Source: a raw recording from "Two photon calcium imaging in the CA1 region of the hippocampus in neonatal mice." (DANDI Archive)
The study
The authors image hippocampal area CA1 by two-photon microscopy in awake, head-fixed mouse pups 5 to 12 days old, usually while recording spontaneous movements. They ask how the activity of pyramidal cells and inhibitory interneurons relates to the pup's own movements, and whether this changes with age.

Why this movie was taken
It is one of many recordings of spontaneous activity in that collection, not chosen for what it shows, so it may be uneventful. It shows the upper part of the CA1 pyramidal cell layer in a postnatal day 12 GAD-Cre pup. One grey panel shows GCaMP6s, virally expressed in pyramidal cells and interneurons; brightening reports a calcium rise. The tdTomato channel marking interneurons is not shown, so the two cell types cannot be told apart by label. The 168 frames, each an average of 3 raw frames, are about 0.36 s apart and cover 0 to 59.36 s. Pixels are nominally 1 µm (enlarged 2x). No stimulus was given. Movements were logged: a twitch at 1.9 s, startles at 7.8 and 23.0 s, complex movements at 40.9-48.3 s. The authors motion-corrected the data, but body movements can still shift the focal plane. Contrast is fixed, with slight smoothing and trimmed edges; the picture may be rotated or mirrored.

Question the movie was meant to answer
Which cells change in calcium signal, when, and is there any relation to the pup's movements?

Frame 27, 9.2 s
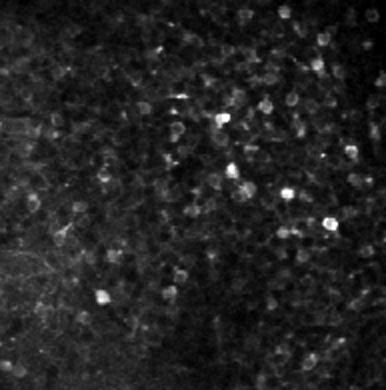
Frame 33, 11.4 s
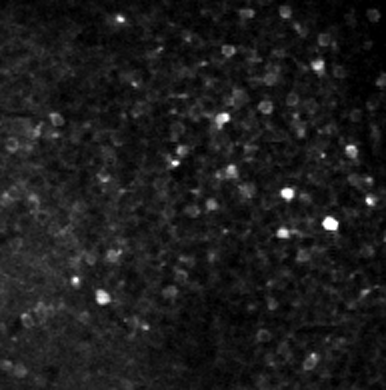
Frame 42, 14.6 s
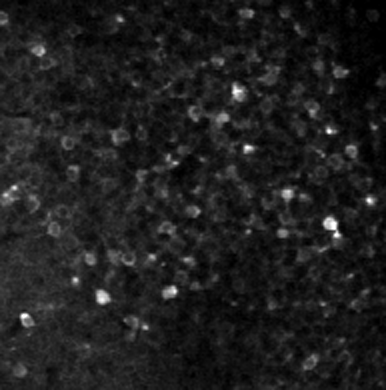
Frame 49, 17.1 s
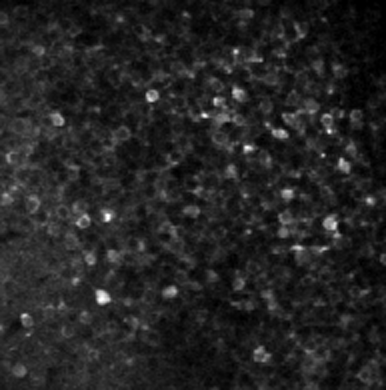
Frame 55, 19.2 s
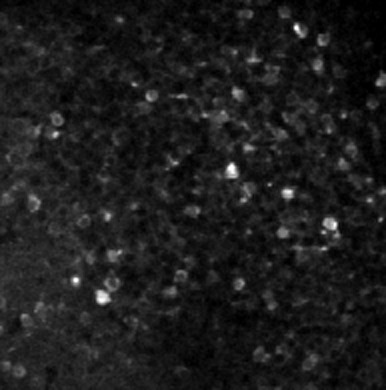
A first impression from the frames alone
A recurring set of CA1 neurons re-fires within about 1-3 s of both startles and the complex-movement onset. Seen in frames: the corner soma is dim at 8.2, 23.5 and 42.3 s and very bright at 9.2, 24.5 and 43.4 s, so its three largest rises each follow a logged startle or the start of complex movements. Somata at matching positions recur at 9.2-10.0, 24.5-25.2 and 42.3-44.1 s. They are mostly less evident at the unlogged crests near 29 and 57 s. Several return more weakly at 37 s without logged movement, and the soma to the corner cell's left also fires strongly at 32 s. This contrasts with the notes' impression that membership changes nearly as chance would predict. Inference: a small, movement-biased subset, perhaps interneurons or highly excitable pyramidal cells, may sit inside an otherwise random-looking population. The main alternative is a focal plane that returns to the same depth after each movement.

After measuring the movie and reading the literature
A few hippocampal cells repeat after three movements
In one minute of recording from a 12-day-old mouse pup, 6 of 419 measured spots in the hippocampus brightened about one to two seconds after all three of two startles and the start of a longer movement, but not after an earlier twitch, and it is untested whether the movement itself or a network rhythm running alongside it is responsible.

What cannot be shown comes first. The cell type is unknown, because the red channel is missing, and the cause is unknown, because three movements all fell on network crests. The strictest cell-wise test went against the claim: if each region must exceed its own 90th percentile at all three events, none of 419 does.

What is seen is narrower. In this P12 pup the corner cell has exactly three large rises, each 1.4-1.8 s after the two startles and the onset of the complex movement. With a fixed threshold, 6 of 419 regions rise after 3 of 3 events where 0.2 are expected. Milder per-cell thresholds still exceed chance (14 regions at the 80th percentile against 2.5, p=0.007; 5 at the 85th, p=0.026), so the corner cell is strong and the rest uneven. Cells chosen on two events rose at the third in 6 of 10, 6 of 14 and 6 of 10, against about one cell at other times. The logged twitch recruits one of the six. One soma the reader named does not belong, and others also fire unlogged at 31 and 37 s.

A returning focal plane is unlikely as main cause: likeness is absent in the first second, and fluorescence decays over seconds. But the rest of the field is also somewhat alike two seconds on, and no z reference exists. Averaging three frames blurs timing to 0.36 s but cannot create repeats; the fixed contrast clips the brightest peaks. Taking one minute out of 25 can make a coincidence look like a rule, and the reader chose the events after viewing.

Brightness crests recur every 5-8 s and movements sit on them (p=0.004). Among all 56 crest triplets the movement triplet ranks first, yet unlogged crests still recruit one to three of the six. In a lower layer of the same pup, 4 of 477 regions followed 4 of 4 twitches, but the same four also rose at 16.5 s with nothing logged. None of three other pups gave a consistent repeat.

The source paper reports that after P9 interneurons stay movement-activated while pyramidal cells are depressed, and counts movement-associated cells. Graf and colleagues found near-random burst recruitment of pyramidal cells at this age. What remains new is a single-pup example of the same cells returning. I hold that the recurrence is real for a few cells, and that movement and crest phase are about equally likely drivers. The full session with tdTomato would decide it.

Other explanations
(1) Post-crest recruitment without a movement drive, about 0.35. For: movement events sit on brightness crests (lag 0.51 s over 5 event times, circular p=0.004); partial recruitment at unlogged crests (3, 2, 1 of 6); in other5 all 4 cells rise at 16.5 s unlogged, and the twitch set ranks 2nd, not 1st, of 35 crest sets. Against: the crest-only ranking in the main movie, 1st of 56.
(2) Returning focal plane as main cause, about 0.07. For: the rest of the field is also alike 2 s after the events (0.15-0.26, far-pair 95th percentile 0.08; 0.16-0.31 against 0.16 after regressing mean brightness). No z-stack, so not testable. Against: no similarity at 0-1 s, lag above 1 s, half-decays 1.8-5.7 s.
(3) Chance overlap of active cells plus choice of events, about 0.08. The nulls keep each cell's activity but not the reader's selection.
(4) Unlogged small movements near 30 and 36 s: one steady bright cell shows bumps within 0.4 s of 4 of 4 logged onsets and also then. One ROI, no tile motion at those times; may be its own calcium.

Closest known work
PMC9363116 (opened; nearest): same data; interneurons stay movement-activated at P10-12, and movement-associated single cells are counted. Left as new here: only the example that the same few ROIs return over three named events, with lag and crest comparison.
PMC9762703 (opened): two-photon CA1, mostly under nitrous oxide; at P10-12 network bursts recruit pyramidal cells almost at random and motifs are fewest. Differs: unsedated pup, interneurons included, a few cells recur.
PMC7486410 (opened): adult early-born CA1 GABA cells, 9 of 9 recruited in locomotion. Differs: adult, genetically identified, running.
PMC10217913 (abstract only): somatosensory stimulation evokes early sharp waves in neonatal rats; mechanism only.

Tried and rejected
Went against the reading: own-90th-percentile test 0 shared; 8 noise sd p=0.076, 50%-of-range 0 shared; twitch added, 1 ROI shared by 4 of 4 events; windows 0-1 and 0.3-1.3 s null (p=0.62, 0.24); all movement crests against others in the main movie only 0.14 against 0.10; unlogged rises and crests; other5 unlogged windows and rank 2 of 35; 0 of 3 other pups; rest-of-field likeness. Excluding the named cells leaves weak similarity, 0.13-0.24 (95th percentile 0.19). 
Rejected: left-border cell as member. Steady-ROI motion proxy: one usable cell. First tile-motion script failed; a check returned nothing and was rerun as 34 and 35. 
Not possible: other 24 minutes of the session, z-stack, tdTomato.

